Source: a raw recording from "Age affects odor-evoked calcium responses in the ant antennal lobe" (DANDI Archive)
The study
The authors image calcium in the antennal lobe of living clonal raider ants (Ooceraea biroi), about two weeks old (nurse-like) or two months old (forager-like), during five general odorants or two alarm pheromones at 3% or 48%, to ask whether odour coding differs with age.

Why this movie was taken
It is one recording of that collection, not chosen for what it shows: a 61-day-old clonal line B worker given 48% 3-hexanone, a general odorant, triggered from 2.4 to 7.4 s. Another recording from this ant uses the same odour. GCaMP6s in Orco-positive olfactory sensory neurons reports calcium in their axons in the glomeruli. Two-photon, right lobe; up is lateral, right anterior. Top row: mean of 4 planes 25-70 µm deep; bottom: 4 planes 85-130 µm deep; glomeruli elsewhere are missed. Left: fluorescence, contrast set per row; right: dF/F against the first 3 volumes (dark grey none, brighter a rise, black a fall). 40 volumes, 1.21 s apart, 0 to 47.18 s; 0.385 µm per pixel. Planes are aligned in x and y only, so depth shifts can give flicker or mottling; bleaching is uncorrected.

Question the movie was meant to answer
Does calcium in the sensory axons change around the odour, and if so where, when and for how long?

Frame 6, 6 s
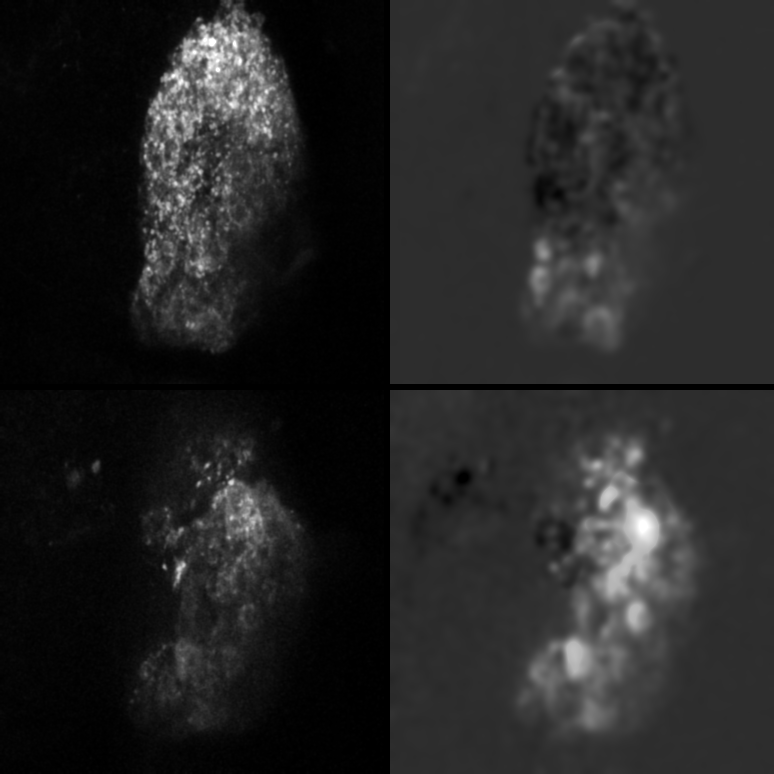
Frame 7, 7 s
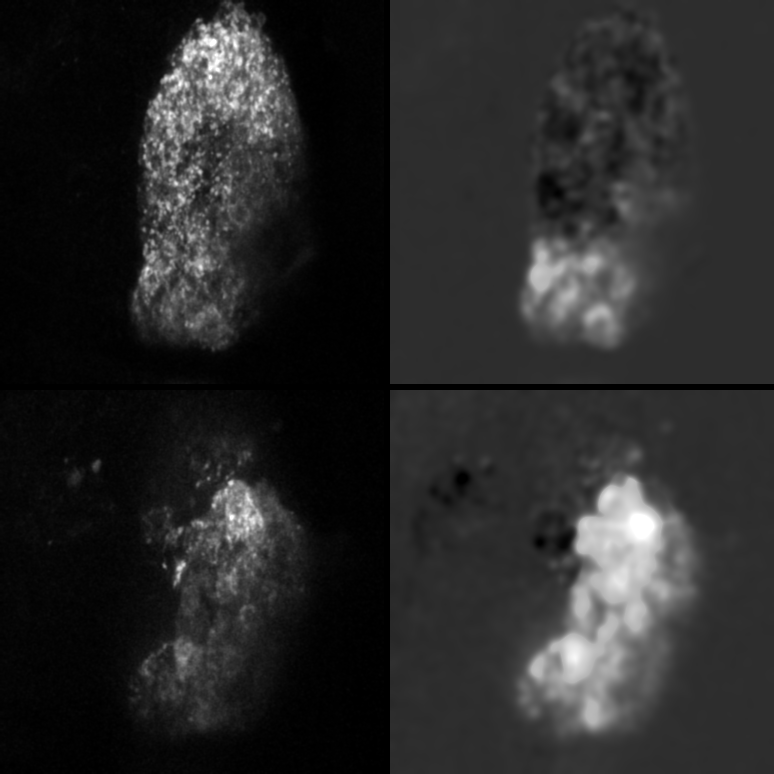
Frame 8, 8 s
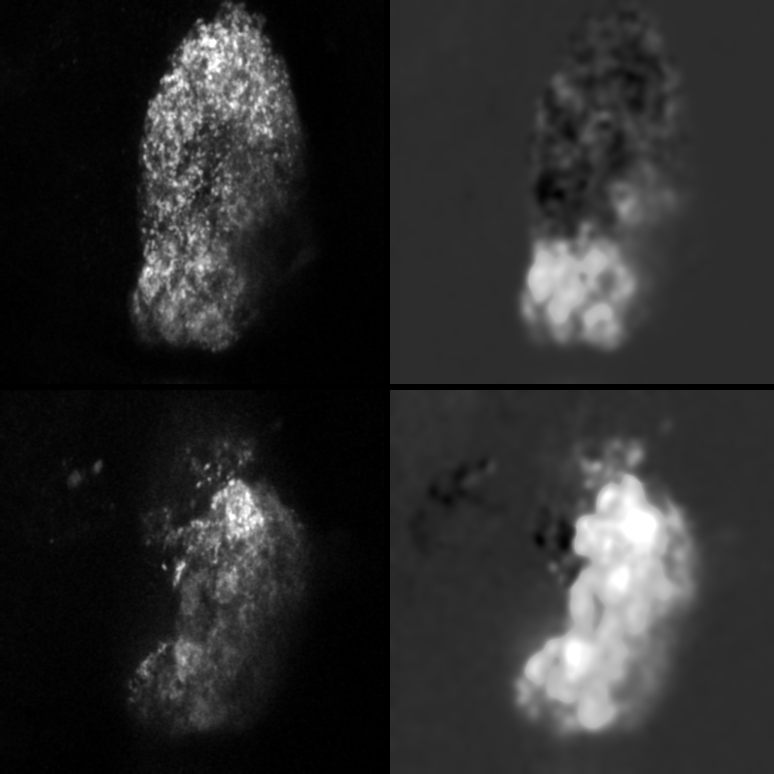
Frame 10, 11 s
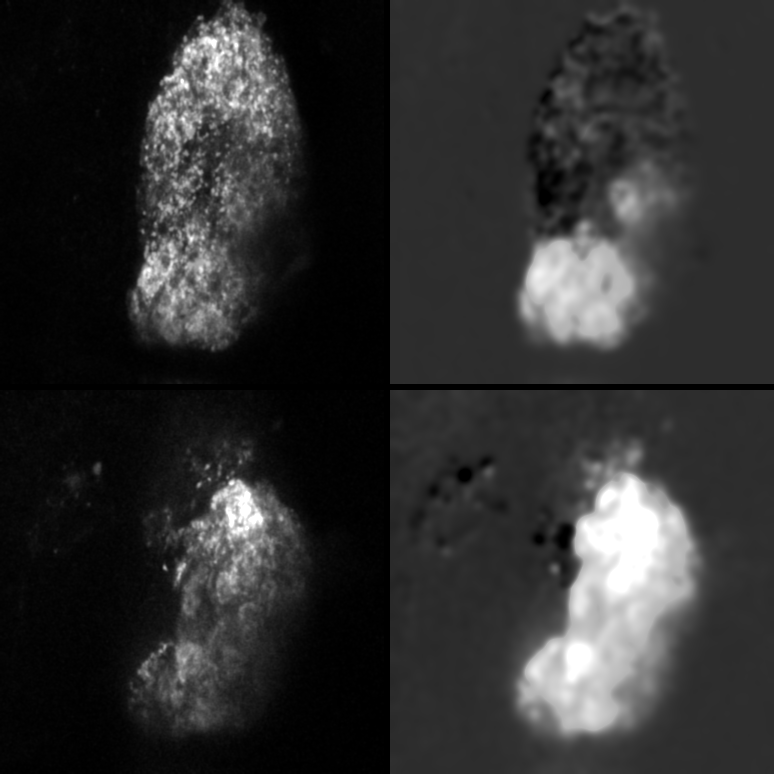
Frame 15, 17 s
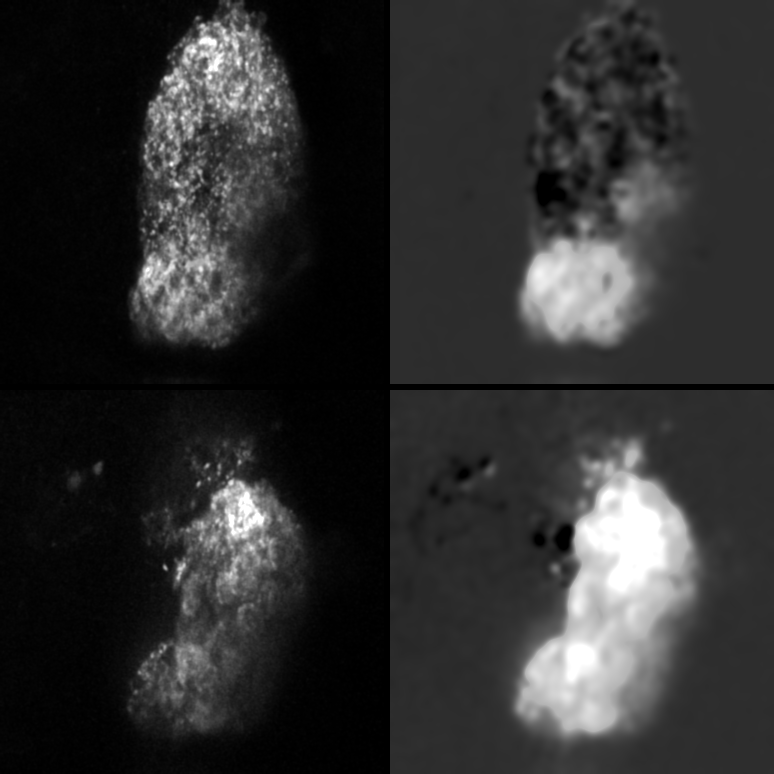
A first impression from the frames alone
First in, last out: the terminals that respond earliest keep calcium longest, and a late recruit recovers first. Seen: the compact lateral deep patch is the first strong response at 5 s, and the same site is the brightest point from 24 s to 47 s. The anterior shallow focus becomes clear only at 7-8 s, fades from about 17 s and is near baseline by about 38 s. Inference: this mirrored order is what a slowly decaying odour concentration would produce, as low-threshold receptors enter first and leave last while high-threshold ones are active only near the peak. It would favour lingering odour over a fixed cell-intrinsic afterdischarge. The larger peak of the core partly explains its persistence, but it also keeps the largest share of its own peak according to the notes.

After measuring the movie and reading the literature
Earliest ant smell responses do not last longest
In one ant's first smell centre, one spot lit up first and was among the slowest to fade after an odour, but across 40 sites in that recording the order of lighting up did not predict the order of fading.

What could not be tested comes first. The files hold no odour measurement at the antenna, no unaveraged planes and no verified single glomeruli. Why calcium lasts is therefore open.

The reader saw a symmetry: terminals that answer 3-hexanone first hold calcium longest, and a late site recovers first. A fading odour read by sensitive and insensitive receptors could produce that.

The two named sites are largely as described. The deep lateral core responds first of 40 sites, with dF/F 1.2 at 4.8 s, though its lead over the second is below the frame interval. It is fourth from last to halve, last to reach 35% of peak, and keeps the largest share at 47 s. The shallow focus starts about two seconds later and halves by about 25 s, earlier than over 90% of sites. Its return to baseline is partly dimming: it ends at -7% of peak uncorrected and +15% with adjacent-lobe correction.

The general rule does not hold in this recording. Over 40 sites, onset and decay ranks are unrelated (rho -0.04, interval -0.36 to 0.26). A stricter set of 32 gives -0.09, and 22 well-spaced sites give -0.01. Simulated fading odour with matched noise gives -0.88, and -0.74 even when most of each trace is mixed from other sites. Decay constants do not follow onset. None of three other recordings with this odour shows the negative order (0 of 3). One is too imprecise to count for much, and a six-site set there was negative. Deep sites alone lean slightly negative, shallow ones positive.

A second check used five hand-chosen sites. At half of the core's peak, four are relatively higher while falling than while rising and one is level; indicator lag on a single simulated drive gives the opposite sign.

What is shown is narrow: two extremes were paired, and one fading concentration with fixed thresholds is not enough for these sites. Separate control of onset and decay at each glomerulus is inference. Lingering odour may still feed the shared slow decay, and so may persistence inside cells.

An early, long-lasting deep lateral site recurs clearly in one of three other recordings and partly in another, the same ant's.

The nearest paper is the source itself, which reports slower decline to 3-hexanone in one glomerulus of old ants. In flies, patterns during and after odour in such axons are unrelated; in moths, odour sticking to tubing slows offsets. Only the null on order is added here, and it is an ordinary result.

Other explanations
1. Single decaying concentration with fixed thresholds (the reader's). About 8% as a full account. For: core, second spot and focus. Against: 40-site order, up/down mismatch. The simulations use one assumed drive shape and one Hill slope, so they exclude this simple family and not every odour-driven model.
2. Lingering odour plus site-specific kinetics. Open, about 40%; needs odour measurement.
3. Cell-intrinsic or network persistence after odour ends. Open, about 40%; cannot be separated from 2 here.
4. Saturation flattening and prolonging the core. About 40% as a contributor. For: flat top 11-17 s. Against: site (154,283) peaks at 6.7 yet half-decays at 26 s, and in rec_16048651 a site peaking near 1.2 half-decays at 37.5 s.
5. Drift and dilution make the weak focus look recovered. About 35% as a contributor. For: end value moves from -7% to +15%. Against: half-decay stays near 25 s under all corrections tried.
6. Scan-depth timing. At most 1.21 s; core-to-focus lag is about 2 s, so at most partial. It could scramble part of the small onset spread (10-90%: 5.6-6.5 s); within-depth tests reduce this concern, and they show no significant negative order.

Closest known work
Nearest: PMC11265976 (opened in part), same data; reports slow decline of 3-hexanone calcium in PGb of old ants; no order test in passages read. What is left as new is only a null: no onset-offset order among 40 sites of one recording, and none in three others. 
PMC5960692 (opened, passages): fly sensory axons; post-odour patterns uncorrelated with odour patterns, with near-rectangular odour pulses. Same: patterns during and after odour can separate in axons. Differs: species, pattern correlation, not latency against decay. 
PMC11449909 (opened, passages): moth receptor neurons; odour sticking to tubing slows offsets, and some sustained activity remains with cleaner delivery. Same: both live causes. Differs: spikes, pheromone. 
PMC3499765 (opened, passages): fly response dynamics depend on receptor type. 
PMC6768483 (opened, passages): higher concentration recruits lower-affinity glomeruli; mouse. 
PMC3240484 (not opened, abstract only): glomerulus-specific durations, rise times and latencies of receptor input. 
PMC5684307 (not opened, abstract only): earliest receptors as odour code. 
PMC2841603, PMC3474990 (not opened): ant and bee antennal lobe imaging.

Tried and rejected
Projection, averaging and excerpting: 4-plane means and blur could merge glomeruli and weaken an order, and they dilute the shallow focus. In simulation, mixing 70% of each trace from other sites weakens rho only from -0.88 to -0.74, so this mixing alone does not erase the order; real mixing from neighbours or unseen planes was not tested. Half of the 33 planes' depth is unsampled between shown planes, so glomeruli that fit the rule may be missed. The clip ends at 47 s, before the core reaches baseline, so its true offset is unknown and 'last out' is a ranking within the clip. Peak normalisation: partial correlations with peak held constant are near zero in the main movie but up to +0.50 in rec_16037035, opposite in sign to the rule. Drift: raw and corrected agree for the main movie. Two earliest sites removed: rho +0.08. Onset against end fraction: +0.25 and +0.30 in the same ant's two movies, -0.21 and +0.09 in the others. Some early sites in the other movies (3.0-3.3 s in rec_16047958) are probably noise; a check removed onsets before 3.6 s. A check's first detector included some motion-prone sites. In the same ant the two 3-hexanone trials differ greatly in extent, so the main movie may be unusually strong.

